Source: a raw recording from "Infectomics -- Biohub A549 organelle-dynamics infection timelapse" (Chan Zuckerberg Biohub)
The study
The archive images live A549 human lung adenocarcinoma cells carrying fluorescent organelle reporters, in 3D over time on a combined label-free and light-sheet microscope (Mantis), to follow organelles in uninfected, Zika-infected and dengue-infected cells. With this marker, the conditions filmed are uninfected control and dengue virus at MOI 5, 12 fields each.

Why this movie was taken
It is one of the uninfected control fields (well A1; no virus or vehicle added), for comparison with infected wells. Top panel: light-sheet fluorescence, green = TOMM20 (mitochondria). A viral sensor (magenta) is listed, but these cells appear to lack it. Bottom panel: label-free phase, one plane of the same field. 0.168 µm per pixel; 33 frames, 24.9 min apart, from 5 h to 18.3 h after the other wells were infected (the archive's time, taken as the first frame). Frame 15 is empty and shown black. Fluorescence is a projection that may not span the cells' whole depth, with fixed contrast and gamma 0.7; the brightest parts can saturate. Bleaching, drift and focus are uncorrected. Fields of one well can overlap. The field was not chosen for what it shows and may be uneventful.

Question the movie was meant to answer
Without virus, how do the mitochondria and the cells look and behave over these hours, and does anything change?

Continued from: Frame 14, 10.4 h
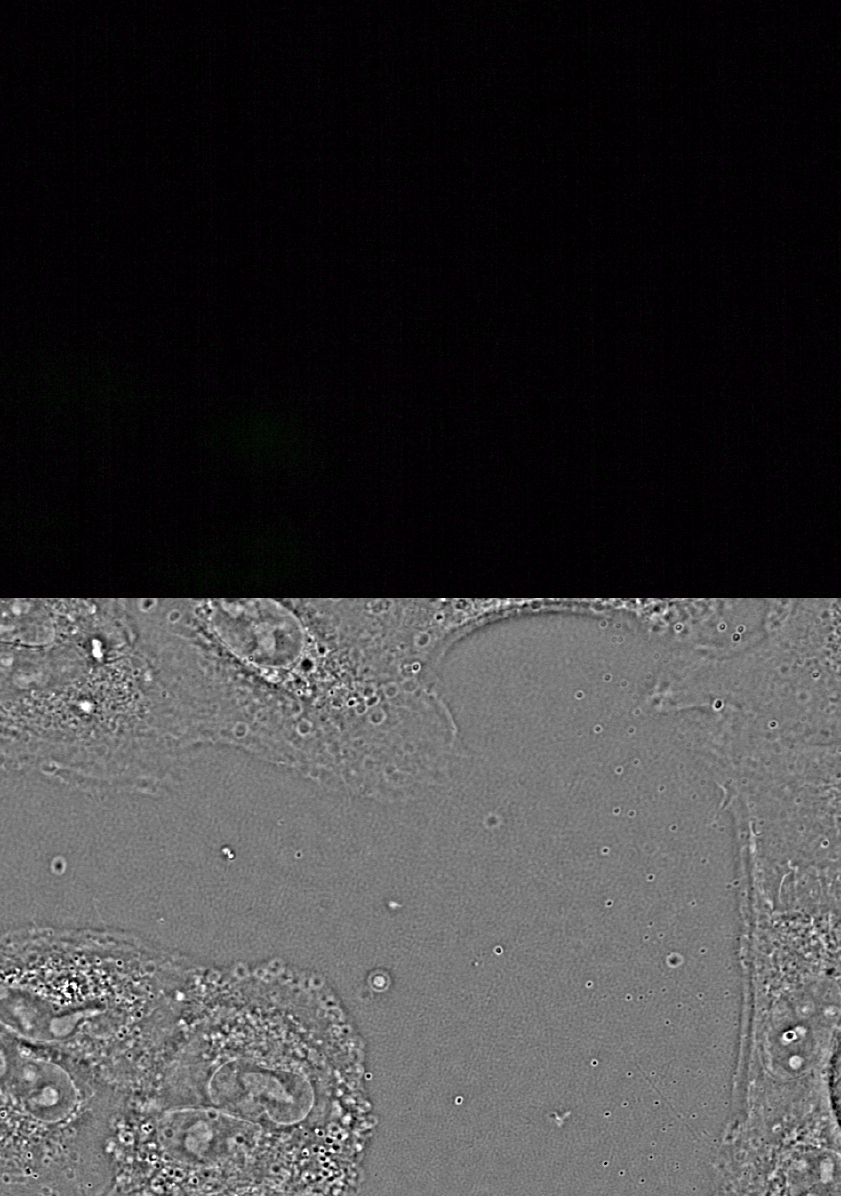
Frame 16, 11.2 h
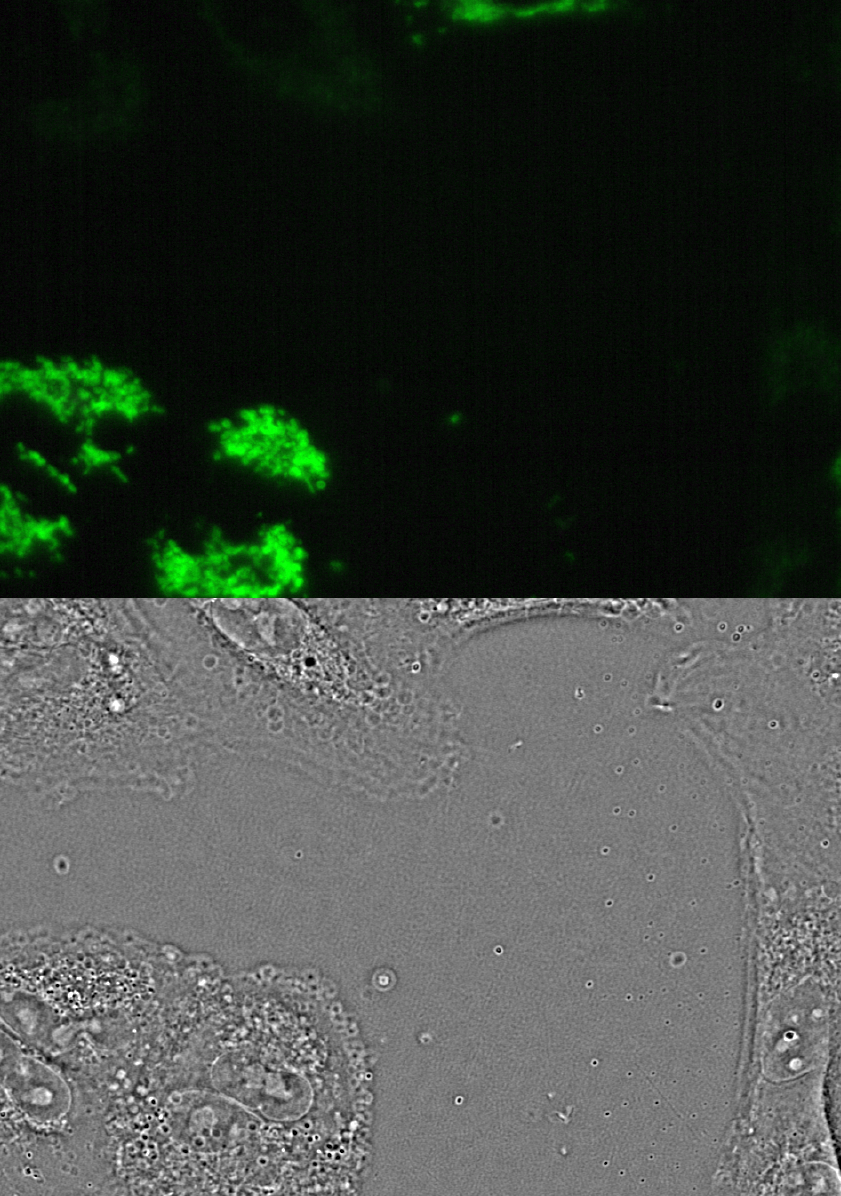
Mitochondrial distribution in the lower-left cells has changed little despite the gap in usable fluorescence. TOMM20 returns in the same cells, supporting an imaging failure at 10.4 h. In the granular cell, mitochondria form a compact cap over the upper nucleus and a thick, partly ring-shaped mass beneath the lower one. The few strands seen earlier along the seam are no longer evident. The stalled migrator keeps its main vesicle-rich mass and a smaller perinuclear cluster, while a short row of mitochondria now lies along the boundary with the nucleus below, probably confined to a narrow strip of cytoplasm. Rounded and rod-like profiles coexist, giving no clear sign of progressive fragmentation.

The upper and right-hand cells show weak perinuclear TOMM20, so they probably express the reporter at a low level rather than lacking it.

At the gap, the upper-right lamella folds again at its tip, while the right-hand cell loses its curved fold, which was therefore transient. The upper cell's front gains little ground. No division or death is visible.

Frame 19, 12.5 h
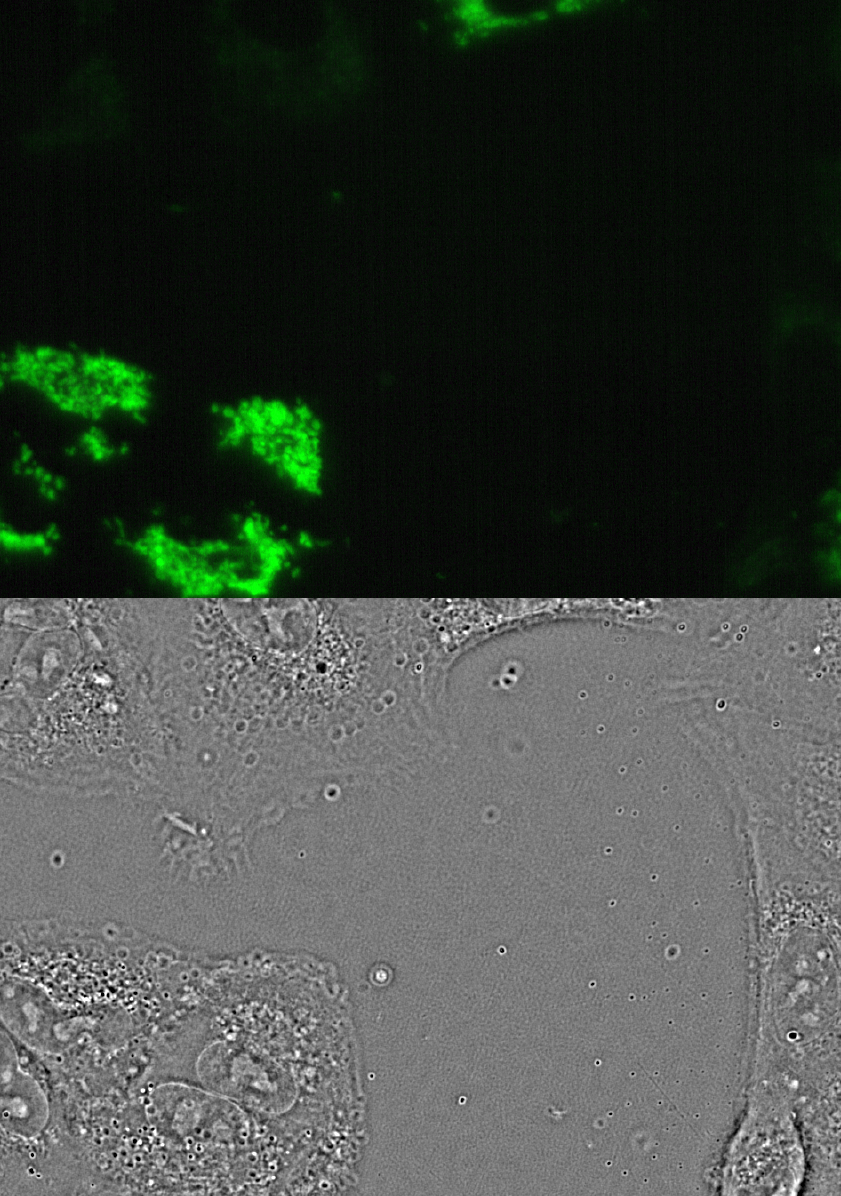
The upper cell redirects its advance. A tall ruffle erupts at 12.1 h from a formerly concave stretch of margin near its junction with the left neighbour, then settles by 12.5 h into a spiky patch at the tip of a new protrusion. The tip lies roughly 14 µm beyond the neighbouring corner and about 20 µm beyond the old concavity, the cell's largest gain so far. Its former leading corner meanwhile flattens and draws back, and its vesicles fan out around the nucleus, suggesting shifted actin assembly and relaxed cell-body tension.

At the lower right, a cell narrows to a neck at 11.7 h, contracts into a thick, rounded body trailing a thin strand at 12.1 h, then elongates again by 12.5 h. Tail retraction could explain this; mitotic rounding cannot be excluded because much of it lies outside the field and no chromosomes are visible. The neighbouring nucleus shifts about 7 µm away, as if released from a pull.

Mitochondria keep remodelling locally: the row beside the lower-left nucleus becomes short, rounded pieces, and the stalled migrator's cluster links to its main mass, then separates. Transport or fission could contribute, but there is no wholesale fragmentation. The granular cell's two mitochondrial masses still do not join, leaving one or two cells unresolved.

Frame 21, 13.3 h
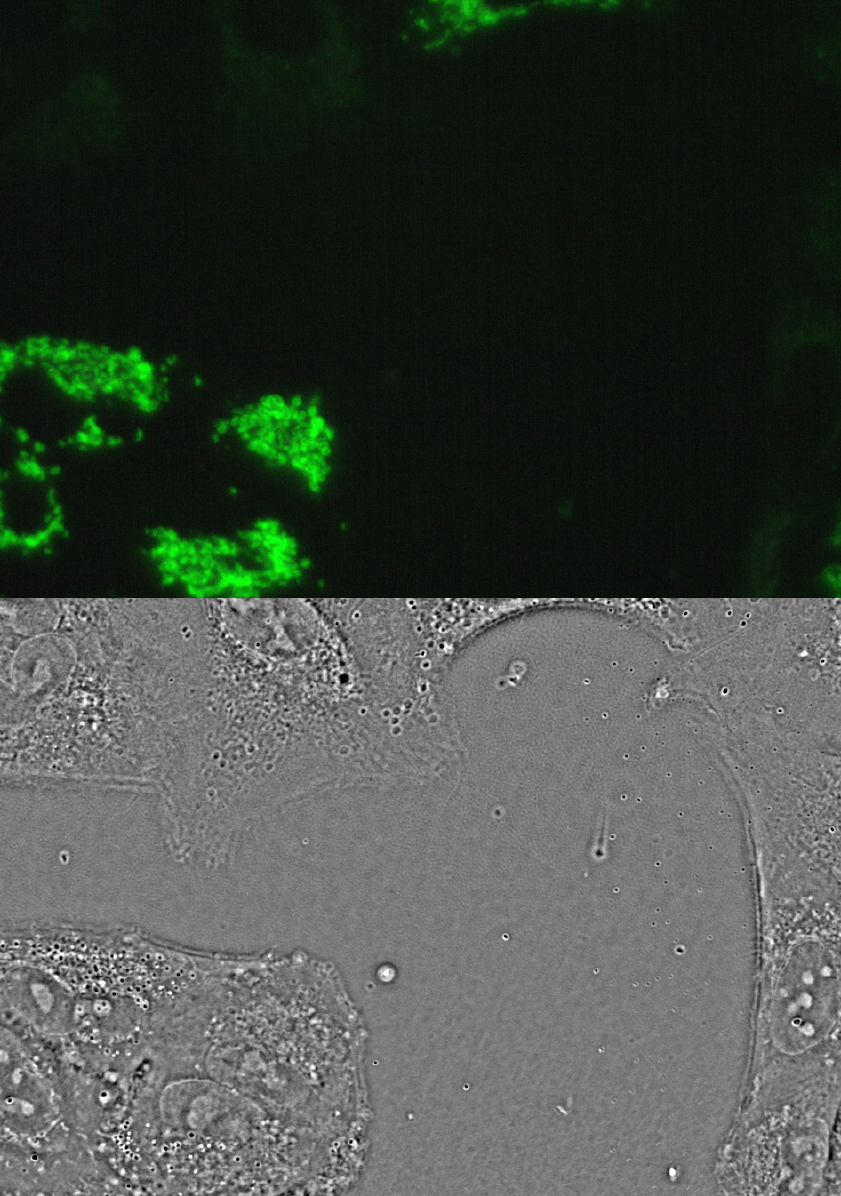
The upper cell's new protrusion is settling but holds its ground. Its spiky patch thins by 12.9 h into a lamella with fine, parallel ridges, probably actin bundles or retraction fibres, and the tip falls back only about 2 µm, so most of the preceding gain is kept, probably by new adhesions. The margin between this tip and the former leading corner stays concave, so both remain probable anchor points. The upper-right lamella's tip folds by 12.9 h, then condenses into a small knot.

The lower-right cell is spreading again after its contraction. Its thick body has flattened, an oval nuclear outline is visible, and no daughter pair appears, so transient contraction with tail retraction now fits better than mitosis, although part of the cell remains out of view.

In the lower-left cells, short mitochondria now partly encircle the lowest nucleus, and the stalled migrator's main mass spreads slightly toward the granular cell. That cell's free rim, densely studded with round bodies at 11.2 h, is now a thin, smooth margin, as if its edge has spread and flattened. Its mitochondria appear as many rounded profiles, some with hollow centres; rounding or curling is possible, but focus could contribute, and they remain clustered around both nuclei.

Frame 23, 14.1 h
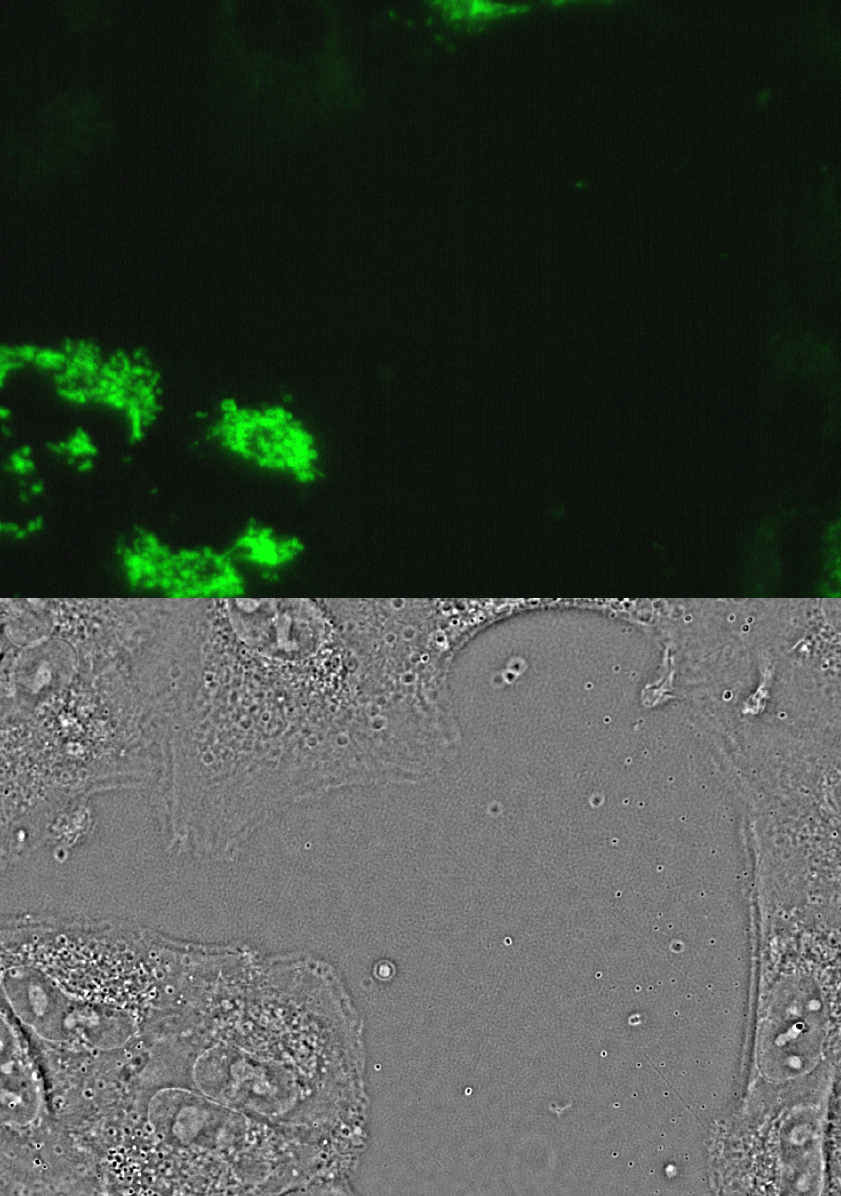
The left neighbour of the upper cell has begun to protrude. Its border is still straight and taut at 13.7 h, but by 14.1 h a lamella reaches about 10 µm into the gap, carrying a granular, folded patch. Local actin assembly has probably overcome the contractile tension that held this edge, all within one interval. The upper cell beside it gains almost nothing but keeps its earlier protrusion. The upper-right lamella's knot flattens, then rises again as a tall ruffle, with a second fold further back.

In the lower left, a dark, steep boundary now separates the lowest cell from the stalled migrator. One or both edges may have thickened or contracted, though focus could contribute. The lowest cell's perinuclear mitochondria become patchy, and the migrator's main mass bends around its nuclear region, where two adjoining nuclear profiles are now clear; it may be binucleate or have a deeply lobed nucleus.

In the granular cell, the lower mitochondrial crescent opens around a clear space and then gathers into two groups joined by a thin strand, indicating redistribution rather than proven fission. Two complete nuclear outlines lie side by side without a distinct border between them, but their mitochondria stay apart, so one or two cells remain possible.

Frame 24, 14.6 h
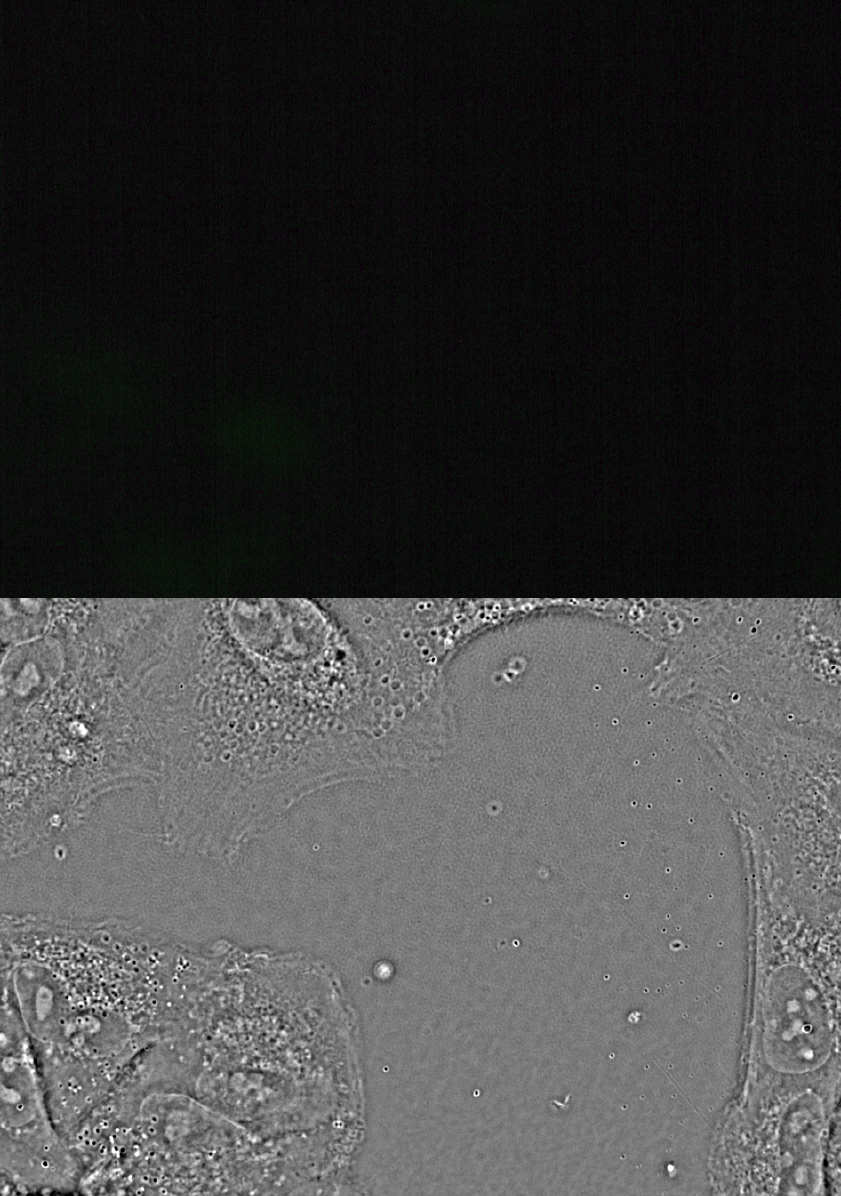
The ruffles raised in the last interval have settled across the upper cells, so the protrusive burst brought little further advance. The left neighbour's granular, folded patch is gone, leaving a thin lamella with a smooth, shallowly concave margin. The upper-right lamella's two tall folds have also flattened, leaving fine fibres near its tip. Actin probably disassembled beneath the folds as the membrane settled, while contractile tension drew the margin taut between adhesions. The upper cell's front hardly moves, and its nucleus and vesicle-filled cytoplasm remain intact.

In the lower left, the steep boundary beside the lowest cell persists, while a short dark edge becomes distinct between the stalled migrator and the granular cell, which the migrator has not passed. Tension or thickening along these contacts probably shifts, though focus may contribute. In the granular cell itself, a fine line now continues the seam from between the nuclei toward the free edge. This favours a border between two apposed cells over one binucleate cell.

TOMM20 fades to a blurred trace in every cell without visible damage, as in earlier imaging failures, so mitochondrial behaviour is unreadable. No division or death is visible.

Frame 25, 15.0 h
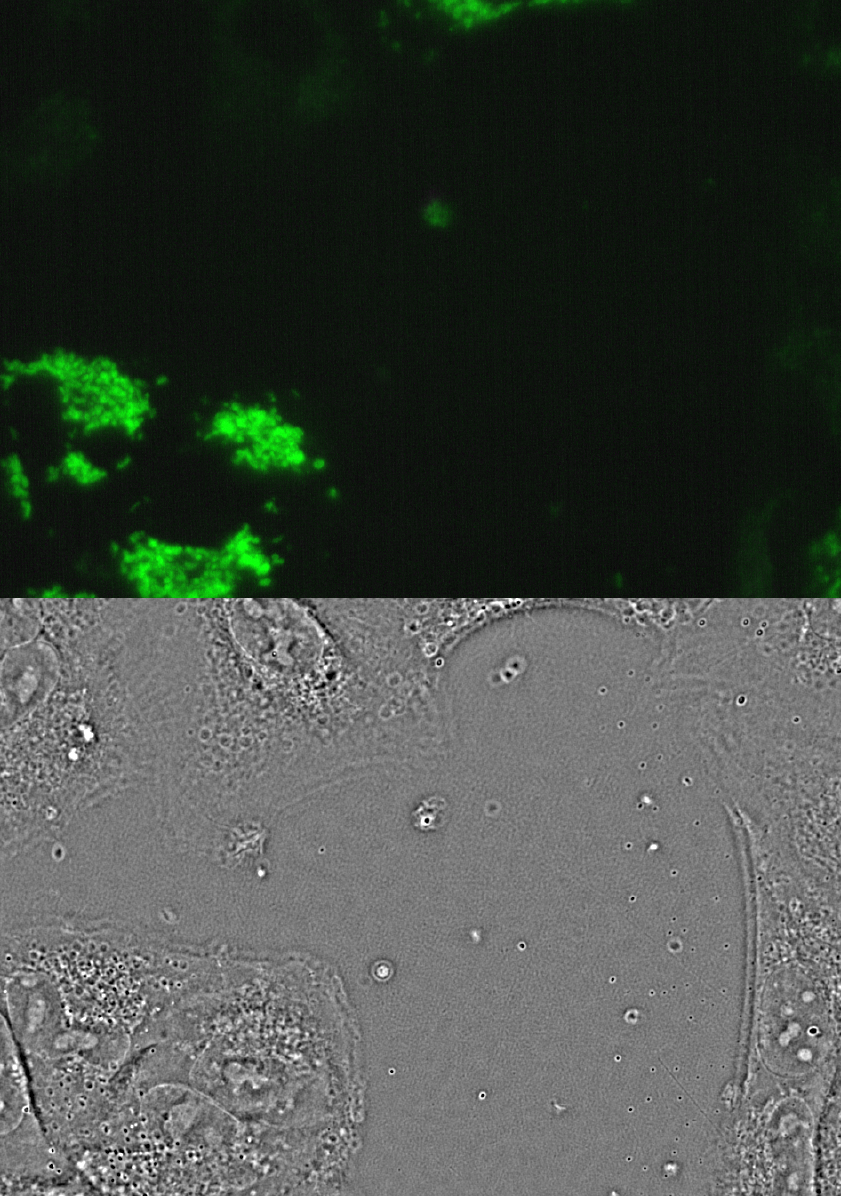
The upper cell is probing with its leading tip again: a compact, granular, spiky patch rises at the foremost point within one interval, where only thin lamella lay before. The margin gains little ground, so this looks like another local burst of actin-driven ruffling at an old anchor site. The left neighbour's lamella stays flat.

TOMM20 returns in the same cells, confirming another imaging failure at 14.6 h. In the granular pair, mitochondria still cap the upper nucleus and cradle the lower one, now as a broader crescent, with a few rounded ones detached toward the free edge. The migrator keeps its main mass and a separate perinuclear cluster. Short rods and rounded profiles persist, without wholesale fragmentation.

The lowest cell's boundary and nucleus shift a few micrometres away from the migrator, suggesting these neighbours are still adjusting position.

A granular body 5–6 µm across, carrying weak TOMM20-channel signal, appears in the gap just off the upper cell's concave margin. It is probably a drifting cell fragment, though autofluorescent debris is possible; no dying cell is visible.

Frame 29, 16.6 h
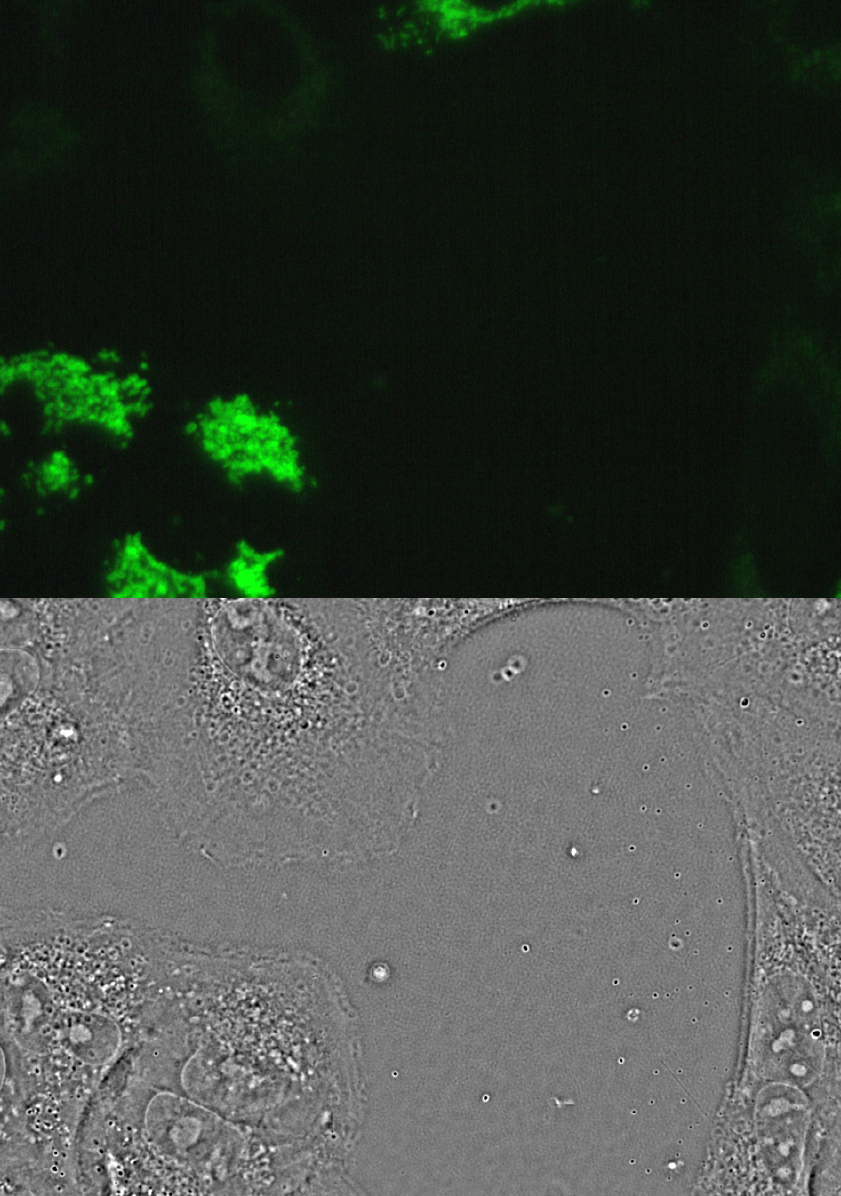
The upper cell broadens its hold on the gap. At 15.4 h a larger folded ruffle rises about 30 µm along the margin from the earlier spiky tip, where the granular body lay at 15.0 h; the body's TOMM20-channel signal has already gone. By 15.8 h the ruffle has flattened and a thin lamella fills the former concavity, which moves forward about 12–15 µm to line up with the tip gained at 12.5 h. It holds through 16.6 h as its nucleus and vesicles shift a few micrometres toward the gap. Actin assembly probably overcame edge tension between the two old anchor points, and new adhesions held. The body may have been engulfed, displaced or washed away.

In the granular pair, the lower crescent separates by 15.8 h into two groups, faintly linked at 16.6 h, and the line extending the seam beyond the nuclei persists, favouring two cells. Mitochondrial strands project briefly from the upper mass and from the migrator at 15.8 h, then withdraw, suggesting transport. The lowest cell moves largely out of view, so these neighbours keep adjusting position. There is no wholesale fragmentation, division or death.

